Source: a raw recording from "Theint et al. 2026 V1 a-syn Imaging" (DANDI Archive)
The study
Lewy body dementias involve alpha-synuclein aggregates in cortical neurons and impaired visual perception. Thy1-jRGECO1a mice received alpha-synuclein pre-formed fibrils, which seed aggregates, or a control solution in primary visual cortex (V1), and were imaged awake through a cranial window over the following months.

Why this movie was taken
It is one of many recordings of spontaneous or visually evoked activity, not chosen for what it shows. The mouse is head-fixed, viewing drifting gratings 1 month after injection; the file does not say which injection. Two-photon imaging of upper-layer V1. Left: jRGECO1a fluorescence, which brightens in neurons and their processes when they fire; it does not report aggregates. Right: the same field as dF/F against each pixel's 30th percentile, black 0% to white +109%; faint flickering grain is photon noise. By protocol, gratings in one of 8 directions last 1 s with 3 s gray between; onsets and directions are not in the file. Recorded at 10 Hz, 4 raw frames averaged, so 0.4 s per frame; 150 frames, 0 to 59.6 s, excerpted from a longer recording. Pixels 1.1 µm. Frames rigidly aligned; motion in depth remains; bleaching uncorrected.

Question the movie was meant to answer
How active are V1 neurons while gratings are shown, which cells brighten, when, and does this differ between fibril and control mice?

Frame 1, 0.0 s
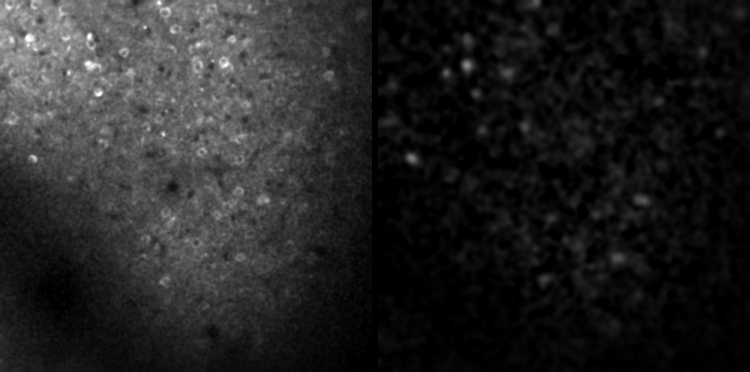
Upper-layer V1 is mostly quiet as the recording opens, with a handful of neurons above their own baseline. The Thy1 promoter drives jRGECO1a mainly in excitatory pyramidal cells. Many somata appear as rings because the indicator fills the cytoplasm and is largely kept out of the nucleus, while the haze between them is neuropil, the packed dendrites and axons. Small dark gaps are probably unlabelled cells or vessels cut across; the broad dark corner is probably shadow from a large surface vessel or the window edge, so silence there is uninformative.

When a pyramidal cell spikes, calcium enters through voltage-gated channels and binds the indicator. In other Thy1-jRGECO1a mice, under anaesthesia, the signal halves within about 0.1 to 0.2 s of the last response peak (PMC6181368), so a soma that stays bright over several 0.4 s frames is probably still spiking. In mouse V1, neurons typically prefer particular grating directions, and inhibition helps keep responses sparse, so each stimulus should recruit a different small subset. The experiment asks whether seeded alpha-synuclein aggregation alters this recruitment.

Here, roughly ten soma-sized spots rise above baseline in dF/F, the clearest being a cell beside the shadow and one in the upper cluster. Steadily bright somata need not be active, since resting brightness also reflects expression. The neuropil shows no clear shared rise, but one frame cannot separate a grating response from spontaneous firing or a decaying earlier transient.

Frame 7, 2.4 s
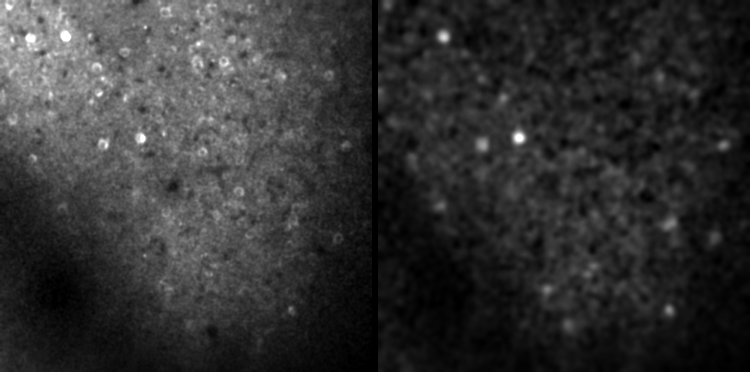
Small, changing groups of neurons fire in turn, and by the end the shared neuropil signal rises too. The cell beside the shadow fades by 0.8 s. A neuron near the top then climbs to a peak at 1.2 s and is gone by 2.0 s, while a cell in the central-lower field builds from 0.8 to 1.6 s. These multi-frame rises and falls fit calcium entering during spike bursts and then being cleared. The onsets are staggered, so no single synchronous volley explains them.

At 2.4 s one mid-field soma jumps from near baseline to the brightest in the field, an upper-cluster cell climbs, and the neuropil between cells brightens to about 14% above its typical level. That probably reflects input shared across many dendrites and axons. A grating could do this, as could arousal or movement. Faint rings drown in the brighter haze, but capillaries and bright resting rings keep their place and contrast, so the rise is better read as activity than as a change of imaging plane.

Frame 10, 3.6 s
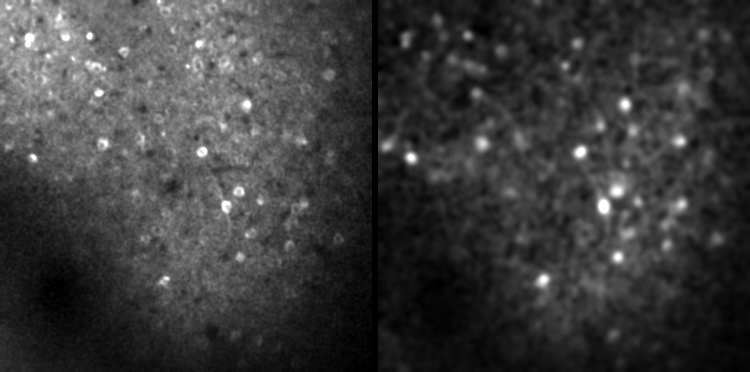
Activity in V1 spreads to many more neurons, and the active group turns over from frame to frame. The soma that jumped at 2.4 s stays bright at 2.8 s and then fades, as after a strong spike burst. At 2.8 s an upper-cluster cell and one or two touching somata on the far side fire strongly. By 3.2 s a neighbour of the first soma peaks, and a neuron in the central field lights up along with a thin process. That neuron is stronger at 3.6 s, joined by several nearby cells and by two low-field neurons, one near the shadow and one toward the far side, as the 2.8 s group fades. The process is probably a dendrite, where backpropagating spikes can admit calcium.

Neuropil across the field holds about 20% above its typical level, with an extra patch beside the shadow at 2.8 to 3.2 s, so a shared drive carries local differences. A grating could recruit cells in sequence as its bars cross their receptive fields, but without stimulus timing, arousal or spontaneous firing fits too.

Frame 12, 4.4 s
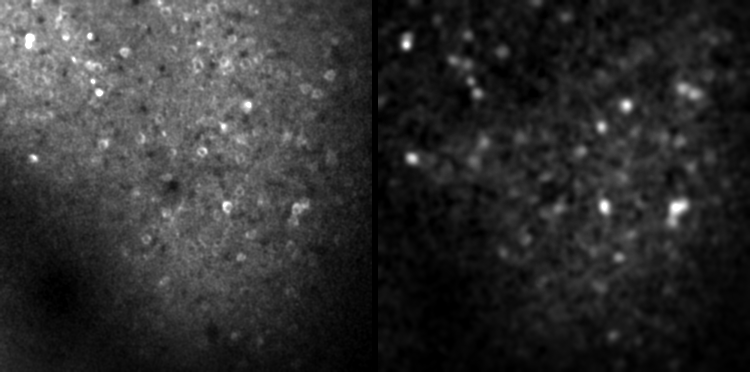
V1 shrinks back to a smaller active group while a different local cluster takes over. Several cells that joined at 3.6 s, including the central neuron's close neighbour and the low-field neuron near the shadow, lose about half or more of their signal by 4.0 s. The low-field neuron on the far side falls less and still holds about half its peak at 4.4 s. The central neuron itself stays high through 4.0 s and is only a little dimmer at 4.4 s; with an indicator this fast, that points to continued spiking more than slow calcium clearance.

On the far side, two or three touching somata climb steadily from 3.6 to 4.4 s, a graded rise that fits accumulating calcium. Their closeness could reflect shared input, though neighbours in mouse V1 often differ in preferred direction. A cell in the upper cluster also brightens.

Neuropil falls broadly, from about 22% to 12% above its typical level, so shared input is probably waning. The capillary network is still in place, and losing half or more of a somatic signal in 0.4 s is within what jRGECO1a allows, so the turnover mostly reflects neurons starting and stopping.

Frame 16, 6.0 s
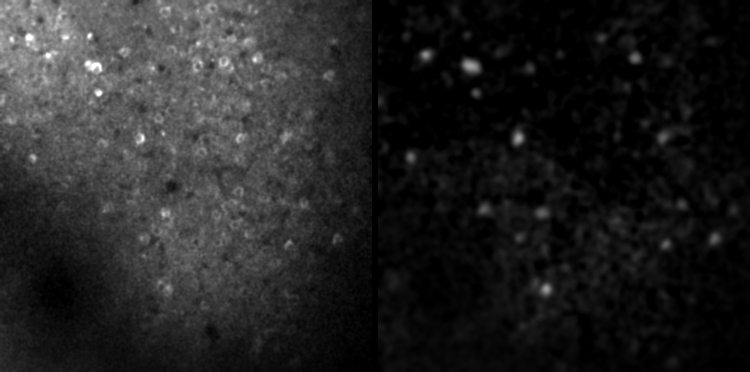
V1 activity subsides, leaving a smaller, scattered set of neurons, and the neuropil falls back near baseline by 6.0 s, most clearly in the upper half of the field. Shared input has probably waned, as it might in a gray interval, although stimulus timing is unknown.

The central neuron dims sharply by 4.8 s, and the touching far-side somata are gone by 5.2 s. At 4.8 s a central-lower cell lights up with a thin process, probably a dendrite, but both have faded one frame later. A far-side neuron peaks at 5.2 s and declines stepwise through 6.0 s, as its firing tails off. Two touching low neurons appear at 5.6 s, when the mid-field soma that jumped at 2.4 s fires again and stays up.

An upper-cluster soma is bright at 4.8 s, falls to about a third by 5.2 s and is bright again by 5.6 s. Calcium clearance and unbinding are quick enough in these mice for separate spike bursts to do this, so short, discrete bursts explain the turnover.

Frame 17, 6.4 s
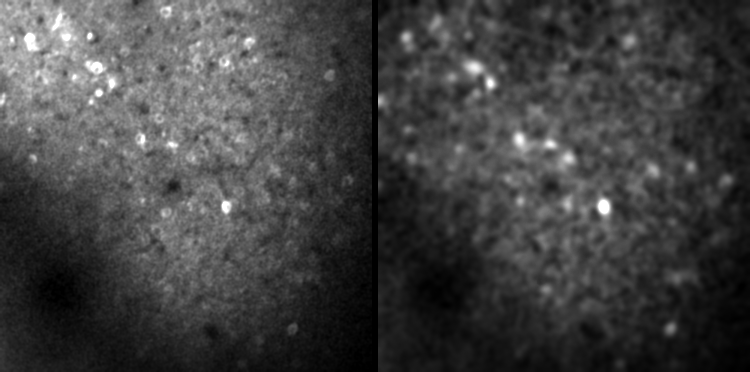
V1 swings from near-quiet to a widespread rise within one frame: neuropil brightens to about 27% above its typical level while a new set of neurons fires. The rise is weakest in the shadow and a dark gap in the central field, so it comes from labelled tissue. Shared input to many dendrites and axons is the likely source, driven by a grating or by arousal, and it resembles the 2.4 s rise.

The central neuron that fired from 3.2 to 4.4 s goes from baseline to the brightest in the field, which fits a strong new spike burst. The mid-field neuron active since 5.6 s rises further as two nearby cells light up, and an upper-cluster cell is joined by a neighbour. Meanwhile one low neuron and several far-side cells drop out.

Many faint rings vanish against the brighter haze, and a thin process, probably a dendrite, appears near the upper cluster. The brighter resting rings lose none of their contrast, so the haze is better explained by calcium in dendrites and axons than by a shift of the imaging plane.

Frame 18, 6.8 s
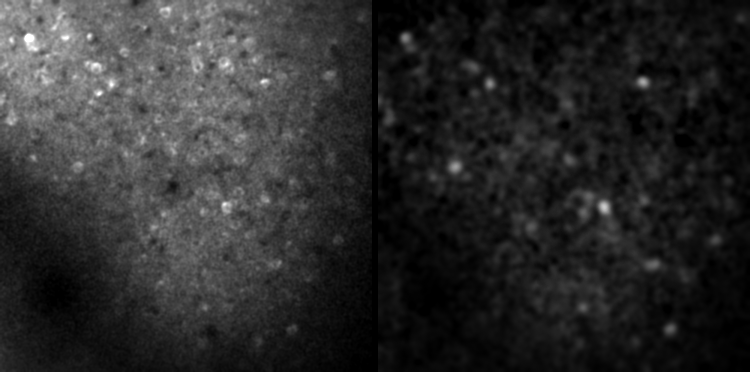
The shared rise of 6.4 s collapses within one frame, leaving V1 with a few active neurons. Neuropil falls from about 27% to 8% above its typical level. This is fast but possible: in other Thy1-jRGECO1a mice the signal halves within 0.2 s once a response ends (PMC6181368), so a brief volley of shared input would look like this. The image is very slightly softened in this frame, which may mean a small movement of the animal, but far too little to produce the swing.

The central neuron is dimmer, at about two-thirds of its signal, but still among the brightest, as expected if it goes on firing at a lower rate. One upper-cluster neuron also keeps part of its signal while another falls to near baseline. The mid-field trio is almost gone, as after a single short burst. A neuron on the upper far side newly brightens, while one near the shadow, already raised at 6.4 s, now stands out as the haze clears.

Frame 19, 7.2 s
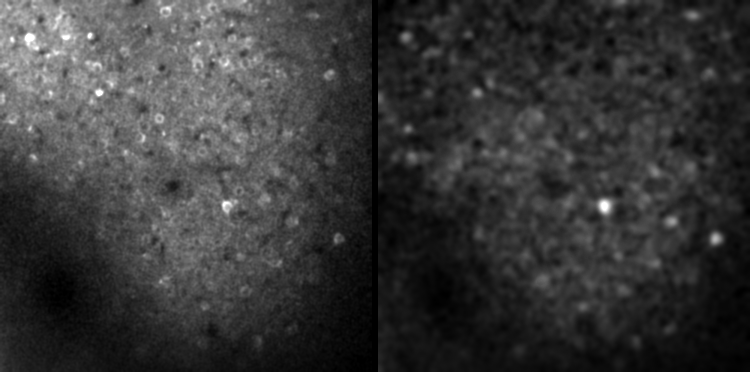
The central neuron brightens again instead of continuing to decay, becoming clearly the strongest signal in V1. A renewed spike burst would do this, adding calcium before the first load was cleared.

A far-side neuron that was faint at 6.8 s also strengthens, and a dimmer soma appears between it and the central cell. Meanwhile the cell near the shadow and the one on the upper far side lose about half or more of what they had above the surrounding haze, as firing stops and the indicator unbinds.

Neuropil recovers to about 19% above its typical level, some two-thirds of the 6.4 s rise. Shared input is probably rising again, in a second volley within one active episode, whether visual or driven by arousal. Capillaries and resting rings have not changed, so the imaging plane is steady. The central neuron, high across three frames, is the clearest single-cell activity here.

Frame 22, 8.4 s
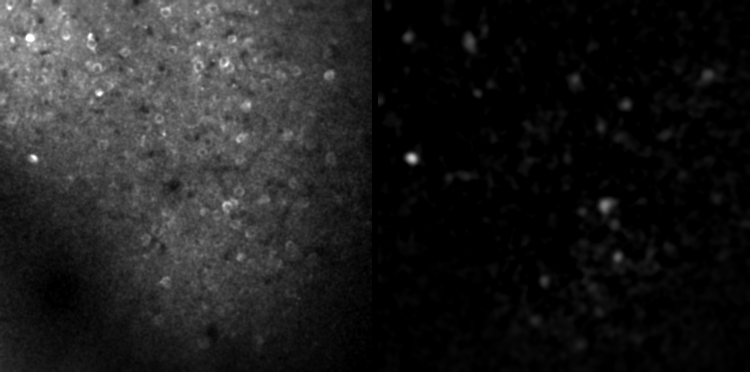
V1 builds to a local burst of firing and then goes quiet. The central neuron peaks at 7.6 s, stays strong at 8.0 s and falls sharply by 8.4 s. Its roughly two-second response fits sustained or repeated spiking, possibly driven by a grating. A close neighbour fires at 7.6 s and fades over the next two frames. Two low-field neurons also fire: the one toward the far side peaks at 7.6 s, 4.0 s after its 3.6 s peak and so one grating cycle later, while the one near the shadow peaks at 8.0 s. The staggered peaks suggest partly independent recruitment rather than one synchronous volley.

Neuropil stands 20% above its typical level at 7.6 s, weakens at 8.0 s and is slightly below it by 8.4 s. Shared input has probably waned, closing an episode of raised activity that began at 2.4 s; running or arousal is a likely cause but was not recorded.

The cell beside the shadow is bright at 7.6 s, dim at 8.0 s and bright again at 8.4 s, probably from renewed spiking. The far-side neuron that strengthened at 7.2 s was bright for one frame, as after a short burst.

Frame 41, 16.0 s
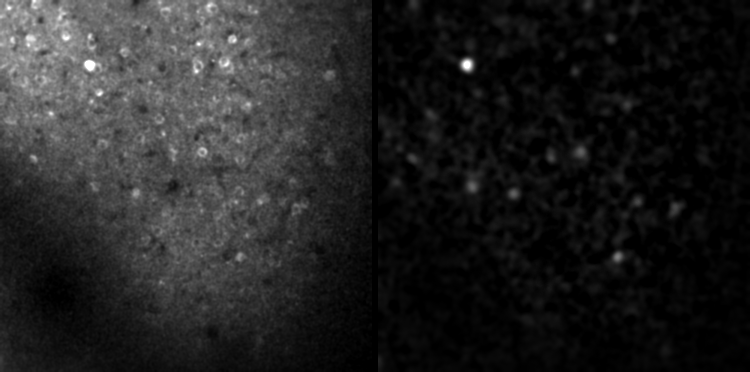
V1 neurons keep turning over in small groups, but one now recurs on the grating cycle. The low-field neuron toward the far side peaks at 11.6 and 15.6 s, as it did at 3.6 and 7.6 s: 4.0 s apart each time, with a fast rise and a decline over about a second. Regular visual drive is the likely cause. Successive gratings should differ in direction, so this cell is probably broadly tuned or answers any grating. A touching pair near the shadow is bright near 11 and 14.4 s, with nearby neuropil also raised at the earlier time.

From 8.8 to 10.0 s the neuropil falls to as much as 18% below its typical level, and again briefly at 12.8 s. Baseline here includes ongoing activity, and resting rings keep nearly all their contrast, so this looks like a lull in background firing rather than dimmer light or lost focus. Both lulls follow the low neuron's response by about a second.

At 14.0 s a mid-field soma with a faint process, probably a dendrite, peaks together with an upper-mid soma and a far-side one. By 16.0 s neuropil is low while one upper-cluster neuron is by far the brightest, suggesting a strong spike burst in that cell.

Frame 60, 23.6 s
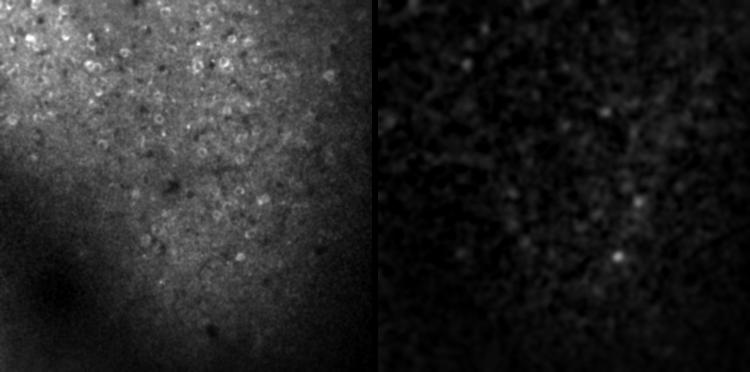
Strong firing in V1 passes between a few scattered neurons, and by 23.6 s the field is nearly quiet. The upper-cluster neuron bright at 16.0 s has faded by 16.4 s, and a central soma fires strongly at 16.8 s. From 18.0 to 18.8 s an upper-mid soma is the brightest in the field, joined by a far-side soma at 18.4 s, and both are weak again by 19.2 s. With so fast an indicator, three frames near the top of the scale imply about a second of sustained spiking. At 22.0 to 22.4 s an upper-cluster neuron and one at the shadow's upper margin fire instead.

The upper-mid soma is undetectable from 20.0 to 20.8 s yet moderately bright at 21.2 s, so it has probably spiked again.

The low-field neuron peaks at 19.6 and 23.6 s and is silent between, now six responses 4.0 s apart. Neuropil drops below its typical level by 20.8 s, about a second after the first of these. Changes of plane would move capillaries and resting rings too, and they stay put, so visual drive is the better explanation.

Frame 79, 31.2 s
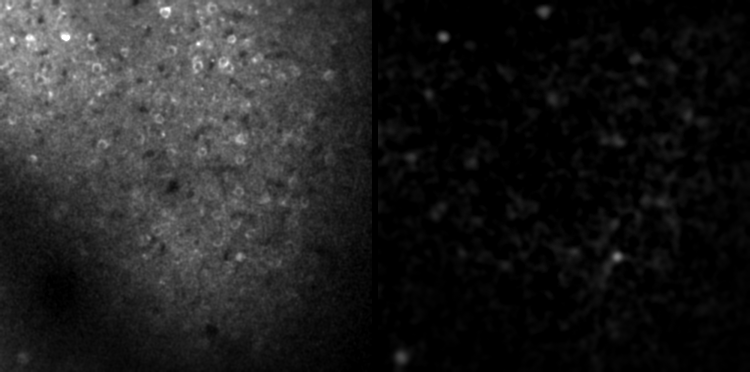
V1 goes from a lull to sparse, shifting firing. At 24.0 s an upper-cluster soma fires strongly, then at 24.4 to 24.8 s the neuropil sinks to about 9% below its typical level while resting rings keep their contrast, so background firing has probably paused. A burst follows at 25.2 s: the upper-mid soma, a far-side soma and a touching low pair light up together. Another upper-cluster neuron is raised around 27.0 s, lapses from 27.6 to 28.4 s and is raised again from 28.8 to 31.2 s, which fits repeated spiking. A far-lower soma, modest at 26.4 s, is the strongest at 28.8 s, stays up at 29.2 s and has largely faded by 29.6 s. At 30.0 s several upper-field somata and one beside the shadow light up together, then mostly fade.

The low-field neuron peaks again at 27.6 s and is rising at 31.2 s, still on the 4.0 s cycle of the gratings. The upper-mid soma's bouts, from 25.2 and around 30.0 s, do not fall at that neuron's phase, so it is not simply repeating the same response.

A soma brightens beyond the shadow at 25.2 to 26.0 s and again at 31.2 s, so labelled tissue continues there, making an overlying vessel likelier than the window edge.

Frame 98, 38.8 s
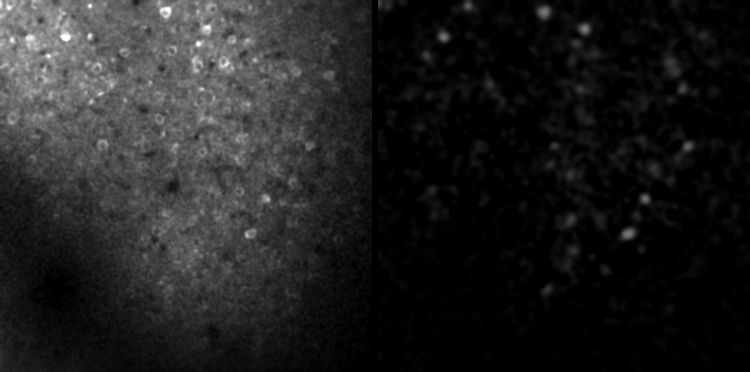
V1 produces bouts of firing separated by two lulls. The low-field neuron peaks at 31.6 s; few cells stand out at 32.4 s; by 33.6 s an upper-cluster soma, a lower neuron and a cell at the upper edge are strongly raised. At 34.0 to 34.4 s the neuropil falls to about 11% below its typical level. At 35.2 s a different upper-central soma becomes the brightest, which fits a strong spike burst, and neuropil rises modestly.

The low-field neuron peaks again at 35.6 s, then from 36.4 s nearly all neuropil falls below its typical level. Resting rings keep their contrast through these lulls, so reduced background firing is likelier than movement or altered light, and suppression after a grating response could account for the second. From 37.2 s roughly a dozen or more scattered somata and the neuropil brighten together, as shared visual or arousal input could produce. Most have faded by 38.8 s.

The upper-edge neuron is raised repeatedly, suggesting renewed spiking. The low-field neuron remains faintly visible at 32.4 and 36.4 s because it is still in the tail of its response. The lower neuron from 33.6 s reappears at 38.8 s, 5.2 s later, so not every return fits the 4 s cycle.

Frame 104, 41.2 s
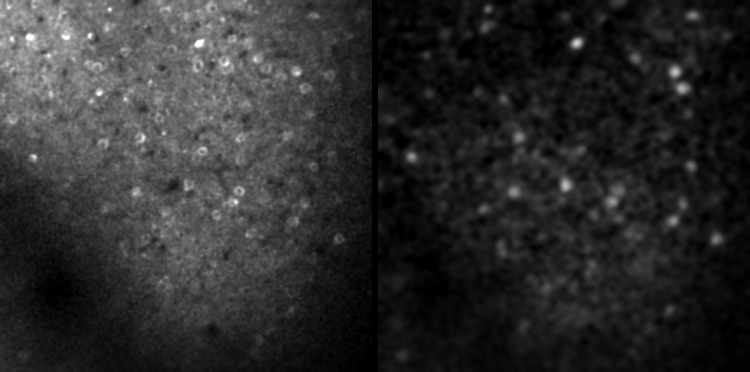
V1 passes through about two seconds of sparse firing, then shifts to a broader rise. One upper-cluster soma strengthens to a peak at 39.2 s and is lost by 39.6 s. The low-field neuron appears at 39.2 s, peaks at 39.6 s and dims at 40.0 s, again 4.0 s after its last response. A lower-central soma stays strong at 39.6 and 40.0 s, then fades at 40.4 s. Neuropil stays near its typical level meanwhile, so these are responses of individual cells rather than a shared wave.

The cell beside the shadow strengthens from 40.4 s and stays raised, while another upper-cluster neuron appears at 40.8 s and becomes the brightest by 41.2 s, probably as spiking continues. At 41.2 s more than a dozen somata and the neuropil brighten together, the neuropil by about 9%. This comes 4.0 s after the 37.2 s rise, so grating-driven shared input could contribute. The fine pattern of brighter tissue partly repeats that of the 2.4 to 8.0 s episode, while capillaries and resting rings are unchanged, which suggests the same broad brain state returning, perhaps with arousal.

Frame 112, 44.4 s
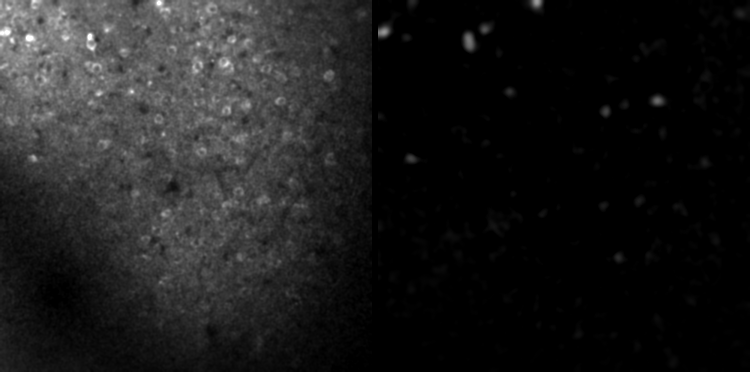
Firing in V1 passes through several short-lived groups before another lull. The broad rise of 41.2 s gives way at 41.6 s to strong signals in two central somata, the low-field neuron near the shadow and an upper far-side cell, all largely lost by 42.4 s. The upper-cluster neuron that was brightest at 41.2 s vanishes by 41.6 s, as calcium clearance and indicator unbinding allow when spiking stops abruptly.

A lower-central soma and a central one build from 42.4 to 42.8 s, the first with a short process, probably a dendrite. Both then weaken, as one of the 41.6 s central cells returns at 43.2 s. At 43.2 to 43.6 s the far-side low-field neuron gives its next response on the 4.0 s cycle, and neuropil rises again. An elongated upper-cluster signal, probably two touching cells, peaks at 42.8 s, dims and is stronger still at 43.6 to 44.0 s, from renewed spiking.

At 44.4 s nearly all tissue drops to about 8% below its typical level, as it did at 36.4 s after the same neuron's response. Resting rings keep their contrast, so background activity has probably been suppressed or withdrawn. The elongated signal and a few others, including the cell beside the shadow, remain detectable as their calcium decays.

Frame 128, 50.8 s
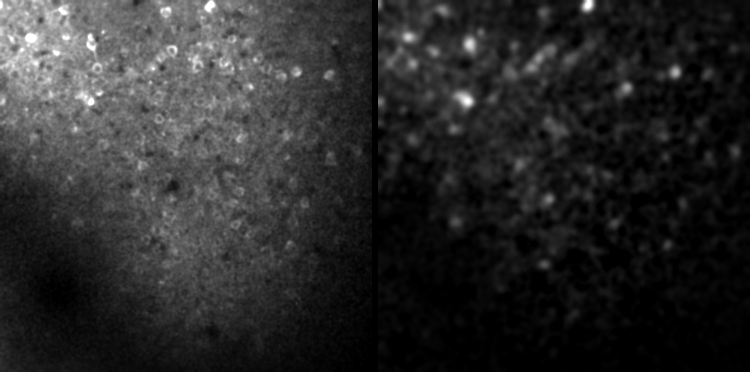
V1 sinks into a deeper lull to 46.0 s, then returns through sparse, changing firing to a broader rise by 50.8 s. At 45.2 to 45.6 s neuropil is about 17% below its typical level and even the somata that stood out at 44.4 s are lost, though resting rings stay in view and in place. Background firing has probably almost stopped. The recovery at 46.4 s takes a single frame, too abrupt for a slow change in blood absorption.

At 46.4 s one soma just below the upper cluster becomes by far the brightest; it stays as strong at 46.8 s, halves by 47.2 s and is nearly gone by 47.6 s, as expected when a sustained burst ends. Then the elongated upper-cluster signal and the cell beside the shadow return, and the low-field neuron responds again at 47.6 s. Different somata follow at 48.8 and 49.6 s, while neuropil weakens.

From 50.4 to 50.8 s the 46.4 s soma brightens again with an adjoining structure, alongside an upper-edge neuron and the upper neuropil. Its return after 4.0 s fits the grating cycle, although it is silent in many other cycles.

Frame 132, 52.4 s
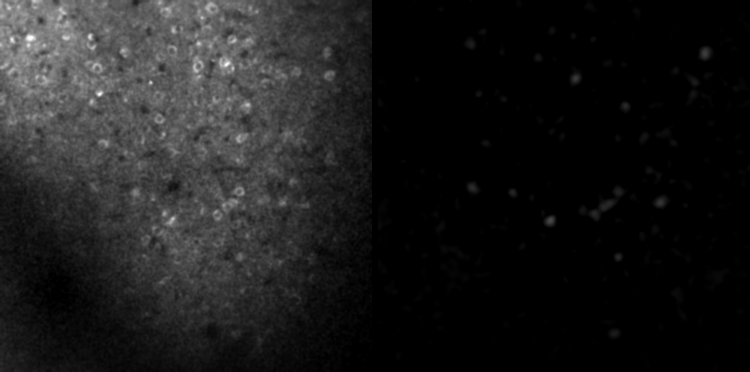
Firing in V1 shifts from the upper cluster to scattered central, lower and far-side neurons, before another lull. The upper-edge neuron loses most of its signal by 51.2 s. The soma just below the upper cluster and its adjoining structure persist to 51.2 s but are gone by 51.6 s, as when a burst ends.

The far-side low-field neuron, rising at 51.2 s, is the brightest at 51.6 s and much dimmer at 52.0 s: its next response on the 4.0 s cycle. A lower-central soma holds at 51.6 and 52.0 s while a neighbour strengthens, suggesting staggered recruitment around the same grating.

At 52.4 s nearly all tissue falls to about 8% below its typical level, though several somata, including the lower-central one, stay weakly raised. The lulls that begin at 36.4, 44.4 and now 52.4 s each start 0.8 s after the low neuron's peak. That timing suggests suppression of background activity after a grating response; stimulus-linked movement or a light change remains possible here.

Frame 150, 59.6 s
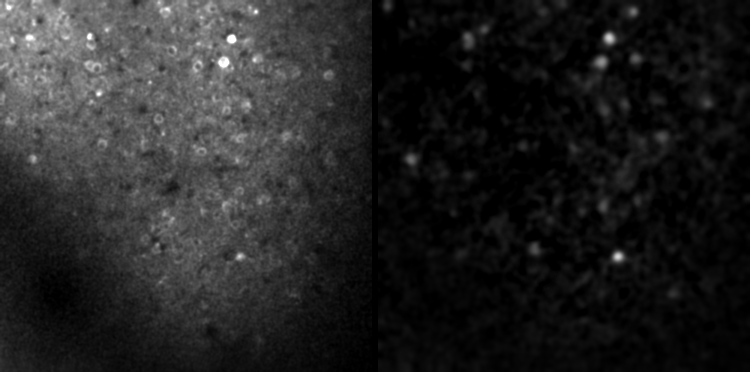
V1 fires sparsely, pauses, builds to a stronger bout at 57.2 s, then nearly drops out before different neurons light up by 59.6 s. At 53.6 s an upper-field soma, nearby neuropil and a touching central pair are raised; from 55.6 to 56.0 s activity favours far-side and lower cells, including the low-field neuron. At 56.4 s neuropil falls to about 9% below its typical level, 4.0 s after the 52.4 s lull and again 0.8 s after that neuron's peak. At 57.2 s two upper somata far outshine the rest, fitting strong spike bursts, while neuropil also rises.

By 58.4 s both signals are lost and most tissue is below its typical level, while resting rings remain sharp, suggesting another lull in background firing. One central soma keeps a weak signal through it. This lull does not fall at the usual stage of the cycle, so not every lull follows a grating response.

At 59.6 s neighbouring upper-cluster somata brighten while the low-field neuron is strongly raised. Its peaks at 51.6 and 55.6 s and this rise bring it to fifteen responses about 4.0 s apart, as grating drive predicts. This recording alone cannot reveal a fibril effect.

